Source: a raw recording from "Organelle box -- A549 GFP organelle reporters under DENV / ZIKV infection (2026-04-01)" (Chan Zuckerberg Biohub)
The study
Live A549 human lung adenocarcinoma cells, each well carrying one GFP-tagged organelle marker, were imaged in 3D every 6 hours on a spinning-disk confocal. Wells were uninfected, Dengue-virus-infected or Zika-virus-infected. The collection allows organelles and cell appearance to be compared across these conditions over time.

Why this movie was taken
It is one of six uninfected control fields with the TOMM20 marker (mitochondrial outer membrane), all from well B2; no virus was added. Two grey panels show one field. Left: GFP-TOMM20, but this channel was not recorded in any of the four frames, so the black panel says nothing about mitochondria. Right: label-free phase, one plane of a volume reconstructed from brightfield. Frames are at 0, 6, 12 and 18 h after the first frame; the archive says only that filming began a few hours after virus was added to the infected wells. Scale 0.352 µm per pixel. Cells can move, divide or detach unseen between frames. No drift or focus correction was added. Fields of one well may overlap and are not independent replicates. The field was not chosen for what it shows and may be uneventful.

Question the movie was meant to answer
Without virus, how do the number, arrangement, shape and phase texture of the cells compare across the four time points?

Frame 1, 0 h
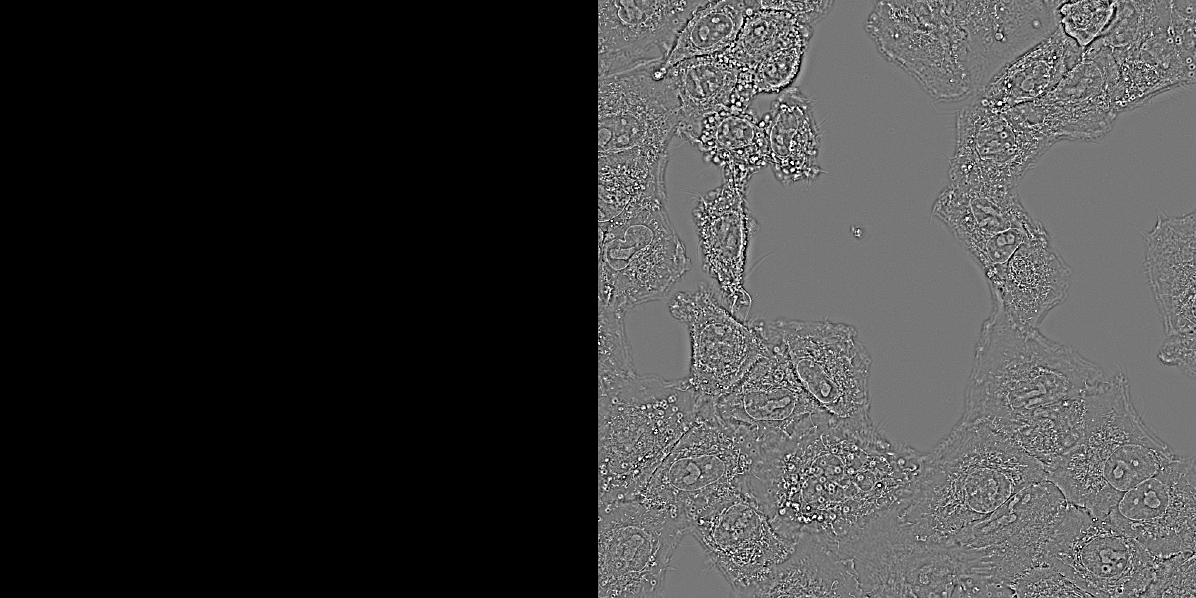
A549 cells are lung adenocarcinoma cells with some alveolar type II character: they spread on the substrate, adhere to neighbours in loose epithelial islands, crawl by extending thin lamellae, and in other cultures divide roughly once a day. This virus-free well provides the baseline against which Dengue or Zika effects such as rounding, vacuolation or cell loss would be judged. TOMM20, part of the import machinery in the mitochondrial outer membrane, was not recorded here, so the evidence is phase contrast from differences in refractive index, and mitochondria cannot be assigned with confidence.

At 0 h the culture is subconfluent and mostly in interphase. Flattened cells form connected strands and sheets around large cell-free areas, and many nuclei show smooth envelopes and prominent, often irregular nucleoli, as expected of cells making ribosomes actively. Thin lamellae and fine filopodia or retraction fibres at free edges suggest attachment and motility. The cells vary: some carry many round, refractile bodies around the nucleus, probably lipid droplets, with lamellar bodies or endolysosomes possible. Since no virus is present, such granularity is not by itself a sign of infection. One compact, high-contrast cell in the upper island could be rounding for division, poorly spread or dying; a single frame cannot say.

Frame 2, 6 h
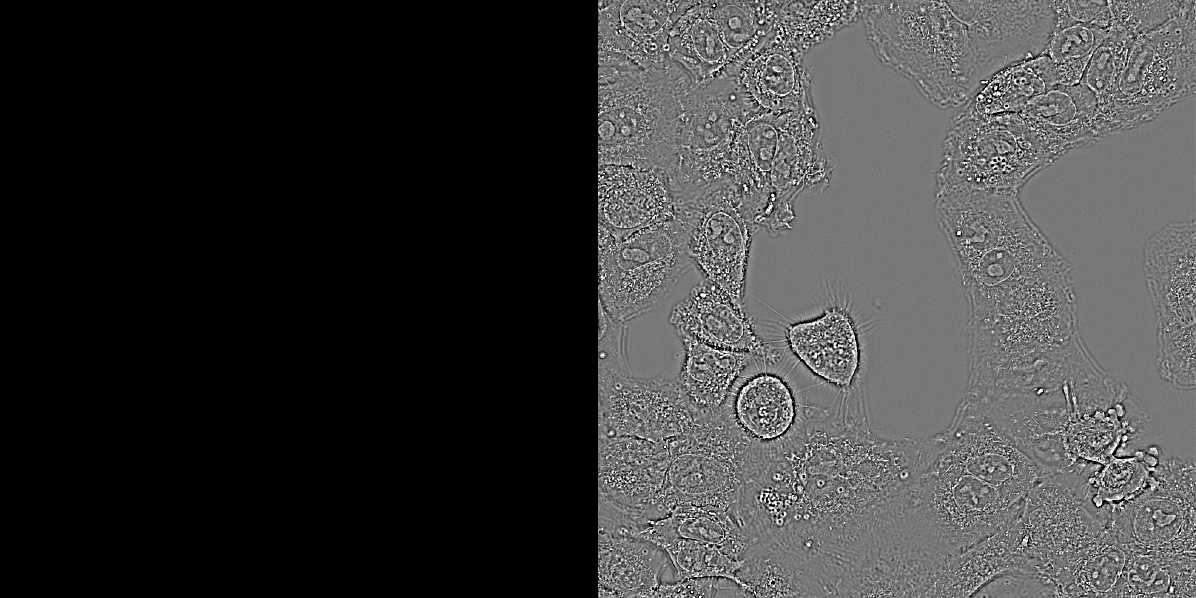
Division is probably under way in this virus-free culture: several cells have given up their flat shape while most neighbours stay spread. Next to the lower-left sheet, two flat cells appear to have been replaced by one round and one angular compact cell, both ringed by fine retraction fibres still tethered to the substrate. Neither shows the smooth nuclear outline and nucleoli of its neighbours, so mitotic rounding, driven by cortical actomyosin tension and osmotic swelling [PMC7423972], is likely, although chromosomes are not resolved. Just beside them, two smaller stacked cells, each with its own nucleus, lie where one broad flat cell stood at 0 h, so another division may have finished unseen.

In the lower-right sheet, two compact, blebbing cells meet at a narrow waist. This fits late cytokinesis, when cortical tension can push out blebs, but apoptosis remains possible. The compact cell in the upper island is gone and smaller flat cells lie there, which favours division over death without proving it.

Cells in the upper-left strand have spread and show fewer refractile bodies, while one large lower cell has gathered many of its own beside the nucleus, perhaps by microtubule transport. Neither rounding nor granule change requires virus.

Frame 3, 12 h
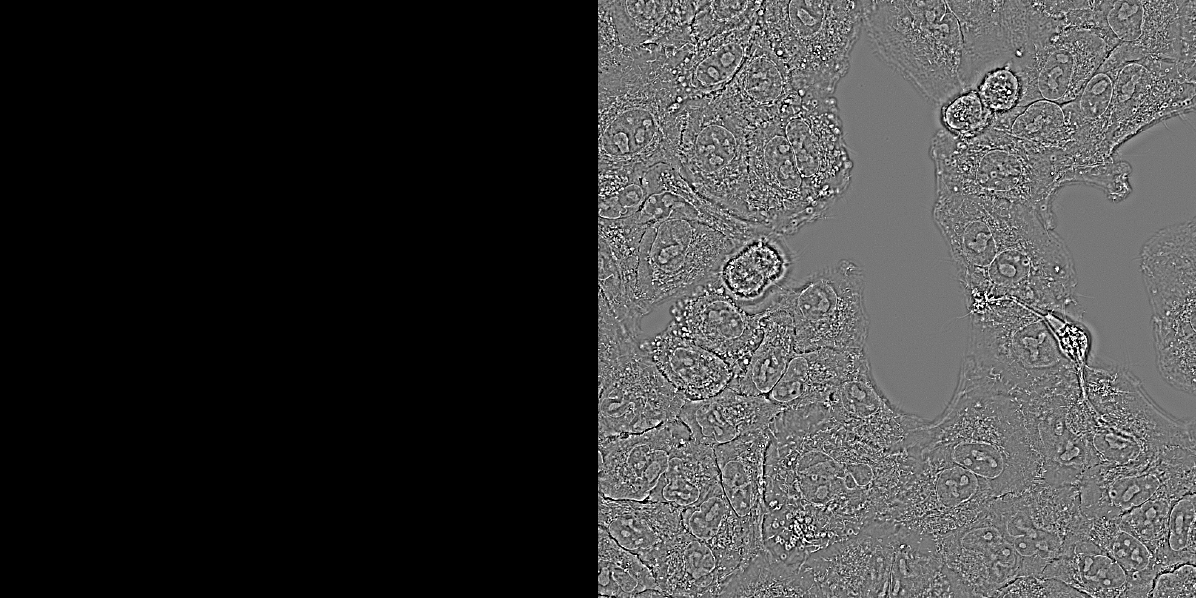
The two compact cells beside the lower-left sheet probably finished mitosis. They are gone, and about four small nuclei in flat cells, two of them closely apposed, now occupy the site and bridge part of the gap. This supports mitotic rounding followed by respreading as integrin adhesions rebuild. The blebbing pair also gave way to flat, nucleated cells, which favours cytokinesis. Apoptosis of one partner is not excluded, because a narrow, bright cell has appeared over the right strand and one of its long processes reaches across the pair's former site; it may be migrating, retracting or dying.

Division continues asynchronously. Two touching round cells in the upper island resemble new daughters, and beside the left strand a rounded, oblong cell is indented at its middle, as expected when the contractile ring begins to cut a cell in two. The lower-left sheet holds more, smaller nuclei with sharper cell borders, consistent with proliferation and tighter packing, though part of the clarity could come from focal plane.

The large lower cell keeps its cluster of refractile bodies. Its nuclear region is divided into a large and a small compartment with an angular border between them, so it is probably multinucleate or deeply lobed. Refractile bodies are again conspicuous along the margin of the upper-left strand, so their decline was not permanent. A lamella extends from the upper-right island into open space.

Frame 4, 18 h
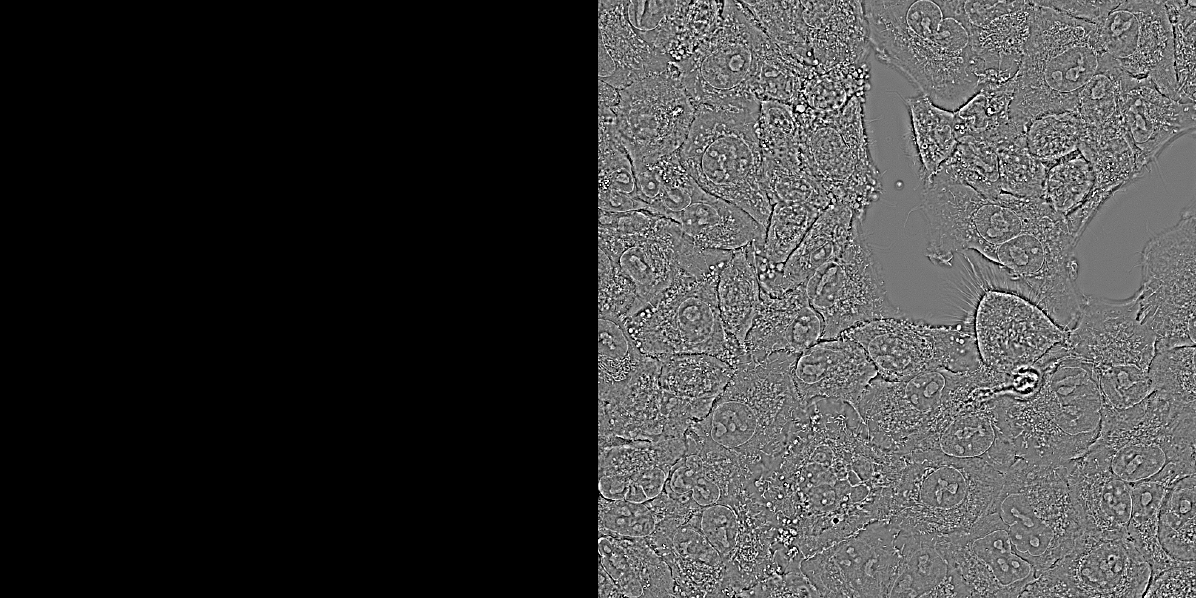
The culture is closing its gaps through division, respreading and crawling: cell-free area falls from about 14% to 5% of the field in six hours. The indented round cell beside the left strand is gone, and flat or narrow cells fill its site, joining the strand to the lower-left sheet. The touching round pair in the upper island has given way to flatter, angular cells, supporting the reading of new daughters that rebuilt their adhesions. Two thicker cells deeper in that island, without clear nucleoli, may be near division, but this is a guess.

Below the right-hand gap, the sheet has advanced roughly 20-25 µm, linking the central strand to the right-hand cell, whose own free edge barely moved. In the upper-right island the notch behind the earlier lamella has filled in, leaving a smooth edge, probably held taut by contractile actin.

Over the right strand, a large cell has pulled in, leaving a fan of retraction fibres and showing no clear nucleus. It is probably entering mitosis, though detachment is possible. Beside it, a small refractile body with a tail probably derives from the narrow bright cell, now favouring death over migration.

The large lower cell's refractile cluster has thinned, with bodies scattered around several nuclear compartments. One compact cell on the left strand is now packed with such bodies. Without virus, the population becomes more crowded and epithelial-like, with little apparent loss.

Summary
A549 cells grow as an adherent epithelial population: they hold to the substrate and to one another, crawl into free space, round up to divide and then respread. At 0 h, flat interphase cells formed loose strands around large gaps, and several in the upper-left strand were loaded with refractile bodies. By 6 h those bodies were fewer. Two cells beside the lower-left sheet had become compact while retraction fibres still tethered them, two smaller cells had replaced a broad one next to them, and a blebbing pair in the lower-right sheet resembled late cytokinesis. By 12 h flat, nucleated cells occupied these sites, about four nuclei where the two compact cells had been, which supports division and respreading. Elsewhere a touching round pair and a round cell indented at its middle suggested further cytokinesis. By 18 h those sites also held flatter cells, and the lower sheet had advanced into both gaps, linking the central strand to a right-hand cell that hardly moved. One large cell had newly retracted, and a small refractile remnant suggests one death. Growth therefore outweighed visible loss, although chromosomes were never clearly resolved.

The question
The movie answers partly. Nuclei and compact cells that could be recognised by eye numbered about 34, 37, 56 and 63 at 0, 6, 12 and 18 h, while cell-free area fell from about 28% to 23, 14 and 5%. Cell number therefore probably rises, but nuclei out of the plane are missed, especially in the first two frames, and migration into the field may contribute. Arrangement changes from strands to broader sheets, most clearly between 6 and 18 h. Most cells stay flat, with compact cells at every time point; many become smaller and more closely packed. Coarse refractile texture in the upper-left strand is strongest at 0 h, drops by 6 h and partly returns in some cells by 12 and 18 h, so it shows no steady trend. Sharper borders and nuclei at 12 and 18 h may partly reflect focal plane. TOMM20 was not recorded, so mitochondria remain unassessed. Two other fields of this well also filled in over 18 h (free area from 30 to 12% and from 39 to 17%), but fields of one well cannot establish the normal range.

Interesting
1. The upper-left cells lose most of their coarse refractile bodies between 0 and 6 h, and bodies are again conspicuous along that strand at 12 and 18 h. They may consume and remake lipid droplets or secrete lamellar bodies, perhaps while recovering from plating or handling. The early decline is fairly certain, since an overlapping field shows it too; the cause is unknown, and cell exchange could contribute. BODIPY and LysoTracker imaging every few minutes, with lipolysis inhibited, would test this.

2. A large, flat cell at the upper centre has a nucleus split by a deep cleft at 18 h, and part of the cleft is already visible at 12 h. The two halves seem continuous below it, so one lobed nucleus is more likely than two nuclei, and it need not follow a recent division. Confidence is moderate. Histone and membrane markers in 3D, with lineage tracking, would decide.

3. The large lower cell shows more than one nuclear outline from 0 h, with an angular border between compartments at 12 h and several compartments at 18 h. It never rounds in these frames, while its refractile bodies gather to one side by 6 h and scatter by 18 h. It may be multinucleate after failed cytokinesis or cell fusion, or have one multilobed nucleus; motor-driven transport could move the bodies. Confidence is moderate for the compartments and low for the causes. A nuclear-envelope marker and lipid dyes, with nocodazole, would test it.

